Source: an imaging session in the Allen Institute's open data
# In a patch of visual cortex, familiar pictures change which cells are active more than how many

A mouse watches eight photographs that it has already seen in 64 earlier sessions. Each flashes for a quarter of a second, with grey in between. One might expect the upper layers of its primary visual cortex to light up with each picture and go dark in each gap. The 478 excitatory cells recorded here did not. They produced 0.50 calcium transients per cell per minute during the pictures, and 0.57 late in the gaps, with a brief lull just after each picture. Pictures lowered the rate by about a fifth in the still mouse and raised it slightly in the running mouse.

Those similar totals hide an exchange. Each picture switches on a few narrowly tuned cells and switches off another set, about a tenth of the population, that is active when the screen is blank. Two thirds of the cells rarely produce a transient. How strongly a picture gets through depends on whether the mouse is running and, for some cells, on where its eye is pointing.

## The circuit and the experiment

Layer 2/3 pyramidal cells receive visual input largely through layer 4, excite one another, and pass their output to higher visual areas. Local inhibitory cells keep their firing sparse. Earlier work with this task found that familiar pictures drive them less, and more selectively, than new ones (Garrett et al., eLife 2020).

The cells lay 175 µm deep, in a field of 350 by 400 µm, in a male mouse nearly seven months old. They expressed the slow calcium indicator GCaMP6s and were imaged 31 times a second. The mouse had been trained to lick for water when the picture changed. On this day the spout was withdrawn and it simply watched. A picture appeared every 750 ms for an hour, typically a dozen times in a row, with 357 changes and 188 omitted flashes. Five minutes of grey came before and after, and ten repeats of a 30-second film closed the session. The mouse ran during 31% of the flashes and stood still during 60%.

A "transient" here is a sharp rise in a cell's fluorescence, well clear of noise. It probably marks a burst, since imaging at this scale misses most single spikes (Huang et al., eLife 2021). Counts depend on the threshold, and were twice as high in the brightest part of the field. A cell "answers" a flash if a transient comes within about a third of a second. "Calcium influx" is the fluorescence signal with the indicator's slow decay taken out. All measurements below come from this one session.

## 1. Five cells answer dependably, and many more contribute faintly

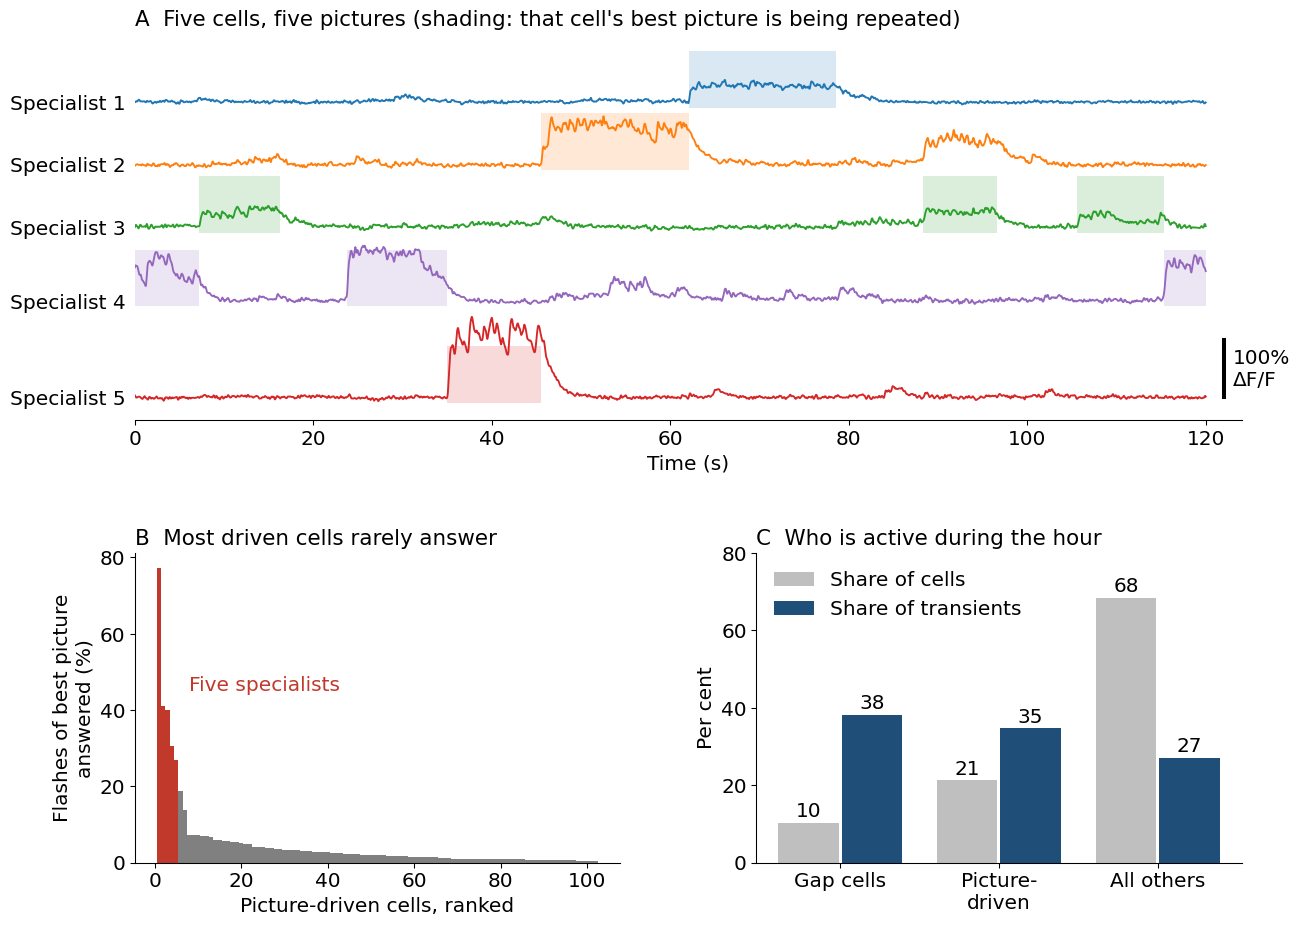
The median cell produced ten transients in the whole hour, and roughly one cell in ten produced none. Half of all transients came from 36 cells. A typical transient raised fluorescence by 16%, while the largest one in a hundred more than doubled it. Transients came in clusters: 38% followed the same cell's previous one within three seconds, three times the share expected from random timing.

At least one picture drove 102 cells (21%) above chance, but the median one answered only 2% of the flashes of its best picture. Just five cells answered more than a quarter, at rates from 27% to 77%; the traces show a stretch when all five were active. Each of these specialists preferred a different picture and answered the other seven on under 2% of flashes on average. They adapted without falling silent. They answered 62% of their picture's first appearances and 38% of flashes after eight or more repeats, by which time their calcium influx had halved.

The specialists do not carry the message alone. The population's fluorescence identified the picture on 81% of held-out flashes, where guessing gives 12.5%. The five alone gave 52%, and everything except the five gave 75%. Even on flashes with no detected transient in any cell, accuracy was 70%. Some of this faint signal may come from the surrounding mesh of axons and dendrites, the neuropil, which by itself gave 56%.

The probable mechanism is a high threshold on top of widespread tuned input. Many cells would receive a little picture-specific excitation, and only a rare close match between picture and receptive field would produce dependable bursts.

## 2. Many of the busiest cells are switched off by pictures

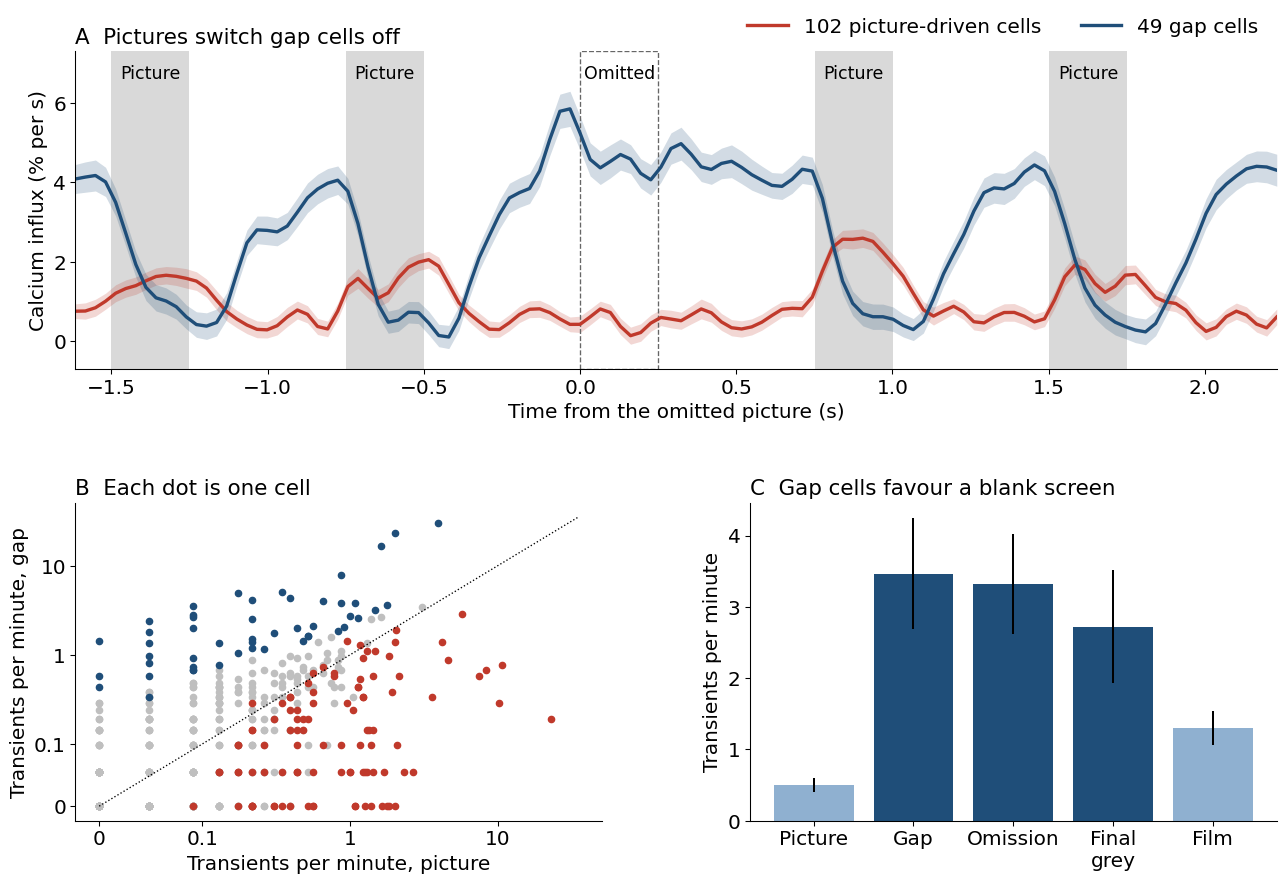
Forty-nine cells (10%) were more active late in the grey gap than during the picture. These gap cells produced 38% of the hour's transients, slightly more than all 102 picture-driven cells together. Their mean rate was 3.5 transients per minute in the gap and 0.5 during the picture. Cells identified in half of the session showed a six- to sevenfold contrast in the other half. The group included three of the four busiest cells in the field, which supplied about 40% of its transients. These three were unusually bright, and two lacked the normal dark nucleus, so they may have been unhealthy.

The group's calcium influx fell by more than half within about 70 ms of picture onset and by about 90% within 140 ms. It stayed low until 150 ms after the picture vanished and had recovered by 300 ms. All eight pictures suppressed the group. The contrast was still fivefold in raw fluorescence, so it is not a by-product of removing the neuropil signal. It was sixfold without the three busiest cells. Leaving those three out does tip the whole population slightly towards the pictures, at 0.49 against 0.42 transients per minute.

Activity that climbs before each flash can look like anticipation. The omitted flashes argue against that. When the picture failed to come, gap cells carried on at 1.03 times their preceding rate (95% interval 0.84 to 1.27), with no further climb. The small peak just before the omission in the figure is probably chance, since omissions were random. On the final grey screen, with no rhythm to predict, the group averaged 2.7 transients per minute. Half of that came from the three busiest cells, however, and the median gap cell managed 1.0, against 1.7 in the gaps and 0.3 during pictures. The group's rate halved during the film, mainly because the three busiest fell from 22 to 2 per minute.

The gap activity did hold a brief trace of what had just been shown. In 29 of the 49 cells it depended on the preceding picture. Across the group it was 2.3 times higher after a cell's best picture than after the others, on held-out trials. That preference was no longer detectable about a second after the picture's onset, during omissions.

The simplest reading is that gap cells combine a standing excitatory drive, which pictures interrupt by recruiting local inhibition, with a short picture-specific rebound. Electrode recordings in this task have also found picture-suppressed cells, some stepping back on and others ramping, without a response timed to the missing picture (Nitzan and Buzsáki, Science Advances 2025). The cells here resemble the stepping kind. They differ from VIP inhibitory cells, which ramp more strongly through omissions (Garrett et al., 2020). Whether they form a distinct pyramidal type is unknown.

## 3. Running changes the shape of the response

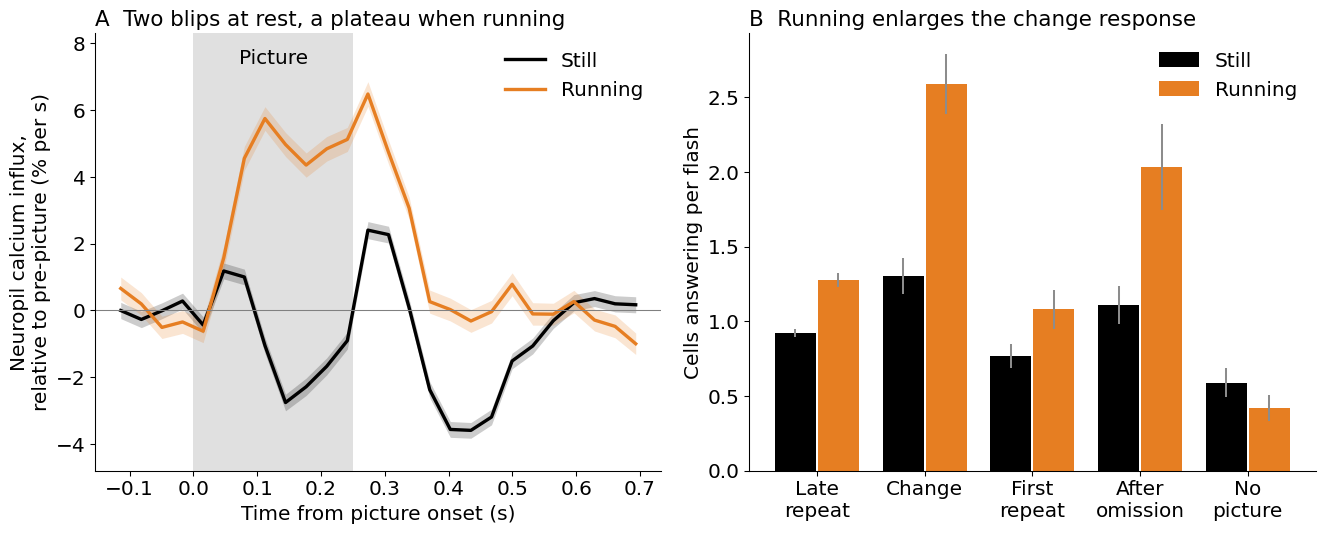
The neuropil pools the activity of many local and incoming fibres, and it responded to the same picture in two quite different ways. In the still mouse, influx rose briefly 50 to 80 ms after onset, then fell below its starting level, reaching a trough near 150 ms with the picture still on the screen. A second, larger blip peaked near 290 ms, followed by a second trough at about 420 ms. The rises and dips nearly cancelled, and fluorescence gained only 0.10% over a repeated flash.

In the running mouse, the response began at the same moment but held a plateau for the length of the picture. Neither dip below the starting level remained, and fluorescence gained 0.82%. The difference held for all eight pictures and in each third of the hour. The cell bodies benefited too: they identified the picture on 94% of flashes during running and 74% at rest.

Arousal, as far as the pupil reports it, does not explain this. With similarly wide pupils, the neuropil gained 0.91% during running and almost nothing at rest. The eye tended to point elsewhere during running, but at matched eye position the identification scores were still 91% and 78%. Running also did not simply exchange gap cells for driven ones, since gap cells were somewhat more active then (3.9 against 3.0 transients per minute in the gap).

Spike recordings have shown that locomotion turns transient responses in mouse visual cortex into sustained ones (Horrocks et al., Nature Communications 2024). Here the resting response actually reversed sign partway through the picture. A likely explanation is a wave of inhibition that cuts excitation short, and that running weakens or outweighs. Inhibitory cells were not recorded, so this remains an inference. The second blip was already rising as the picture vanished, too early to be purely a response to its disappearance. It may be partly a rebound, like the 5 Hz oscillation that familiar stimuli evoke in this area (Gao et al., Journal of Neuroscience 2021).

## 4. A change of picture recruits extra cells for one flash

Among the 429 cells outside the gap group, a much-repeated picture drew an answer from 0.9 cells per flash at rest and 1.3 during running. With no picture, the count was about 0.5. A changed picture recruited 1.3 cells at rest and 2.6 during running. Counted above the no-picture background, a change therefore multiplied the response two- to threefold in both states. Running may simply enlarge all responses, without singling out changes. The advantage lasted one flash: at the first repeat the counts were back down to 0.8 and 1.1.

An unchanged picture also gained if it followed an omission, reaching 2.0 cells during running. At rest that gain was small and uncertain. A pause of 1.25 seconds in place of the usual half second thus reproduced much of the running change response, with nothing new on the screen.

This fits fast adaptation, although a general response to surprise is not excluded. Synapses used by one picture would weaken and then recover within seconds, while a different picture would arrive through rested ones. A model built on such synaptic depression matches neural activity and behaviour in this task (Hu et al., PLoS Computational Biology 2021).

The mouse still reacted to changes, although they earned it nothing. When running, it slowed by 7.5 cm/s about half a second after a change, against 2.8 cm/s after a repeat. This may be a remnant of its trained habit of stopping to lick.

## 5. Eye position gates two cells, and an eye movement may mimic a rebound

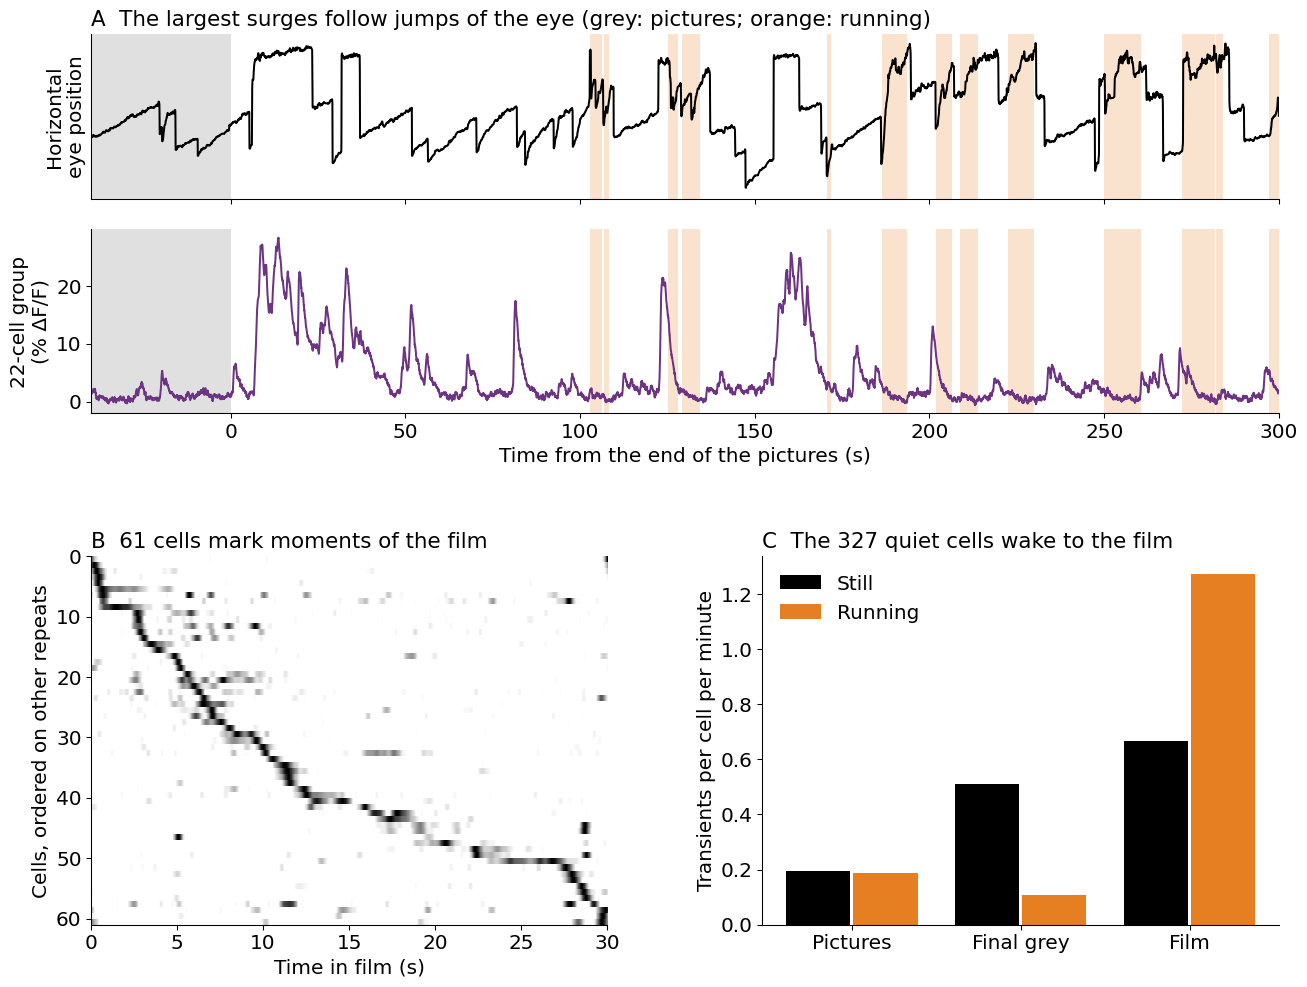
Two of the five specialists owed much of their apparent unreliability to the eye. With the eye in one outer third of its horizontal range, they answered 63% and 67% of their preferred flashes. In the opposite third they answered 5% and 2%. This held early and late in the hour, and whether the mouse ran or stood. The other three depended little on eye position. Presumably a shift of gaze slid the critical feature out of the two cells' receptive fields.

The eye also complicates what happened when the pictures stopped. The next 30 seconds were busier than any 30 seconds of the preceding hour, at 1.2 transients per cell per minute, although the mouse stood still. It looks like a circuit rebounding from an hour of suppression. Gap cells did become more active at once. But the main surge began six seconds later, when the mouse blinked and its eye jumped to one extreme, and it came largely from 22 scattered cells.

Those same cells surged twice more on the grey screen, each time after a similar jump, reaching 11 to 14 transients per minute. A few briefer bursts came without such a jump. During the picture hour, 25 jumps in that direction at rest raised their rate ninefold, while other cells outside the gap group rose threefold. The 170 jumps in the opposite direction did not excite the group. During running on the grey screen, the group stayed nearly silent even with the eye at the same extreme, though the eye was then tracked only half the time.

Mouse visual cortex receives a direction-specific, non-visual signal about rapid eye movements from the pulvinar nucleus of the thalamus (Miura and Scanziani, Nature 2022). That could start these surges. But they lasted seconds, so a visual cause, such as an edge of the screen or eyelid entering receptive fields, is also possible. Either way, most of the surge cannot safely be attributed to the end of the pictures.

## 6. Part of the quiet majority wakes to a film

The 327 cells that were neither picture-driven nor gap cells managed 0.2 transients per minute during the pictures. In the film they reached 1.3 during running and 0.7 at rest. The resting figure is not far above their 0.5 on the final grey screen, which includes the surges. Running had done little for them during the pictures, and on that grey screen they were quieter during running than at rest. In these cells, running appears to amplify a suitable input without supplying any drive itself.

Sixty-one cells produced a transient at the same moment of the film on at least five of its ten repeats, where chance would give fewer than one such cell. Forty-two of them came from the quiet majority, about one in eight of that group. Seven had not produced a single transient in the hour of pictures. A cell's activity during the pictures barely predicted its activity during the film (rank correlation below 0.2).

It is tempting to conclude that long familiarity had silenced these cells, but one comparison urges caution. An average third of a second of film recruited 1.5 cells at rest and 3.1 during running. That is only a little more than the 1.3 and 2.6 recruited by a change to another familiar picture. The film may wake more cells chiefly because it keeps changing and offers far more patterns than eight. Narrow tuning and short-term adaptation could account for much of the silence. Without new pictures in the same session, the contribution of learning cannot be separated out.

## 7. Neighbours do different jobs

Driven cells within 50 µm of each other preferred the same picture in 12% of pairs, against 13% by chance. The five specialists lay 60 to 190 µm apart. Gap cells did not cluster either: the nearest other gap cell was 27 µm away on average, just as for randomly chosen cells. Driven cells as a whole were only slightly more concentrated in the field than chance predicts.

Fluctuations in influx were weakly shared at short range, with correlations of 0.04 to 0.06 within 25 µm and about 0.001 beyond 50 µm. Clear transients, however, correlated at only about 0.002 at every distance beyond 15 µm. The short-range similarity is therefore probably shared light more than shared firing. This fits the known intermingling of preferences in rodent visual cortex, where a cell's role depends on which inputs it selects and little on its exact position.

## What this patch of cortex does

In this mouse, a familiar picture was marked by a burst in about one recorded cell, often none, by faint signals in many more, and by a pause in the cells that fire on a blank screen. Running prolonged and enlarged the response, and a change of picture enlarged it further. A reasonable guess is that the pause is itself useful. Higher areas could learn from the gap cells that something has appeared, and from the sparse driven cells what it is. Testing that would require knowing where each group sends its axons, and whether the balance between them shifts when the mouse is working for reward.

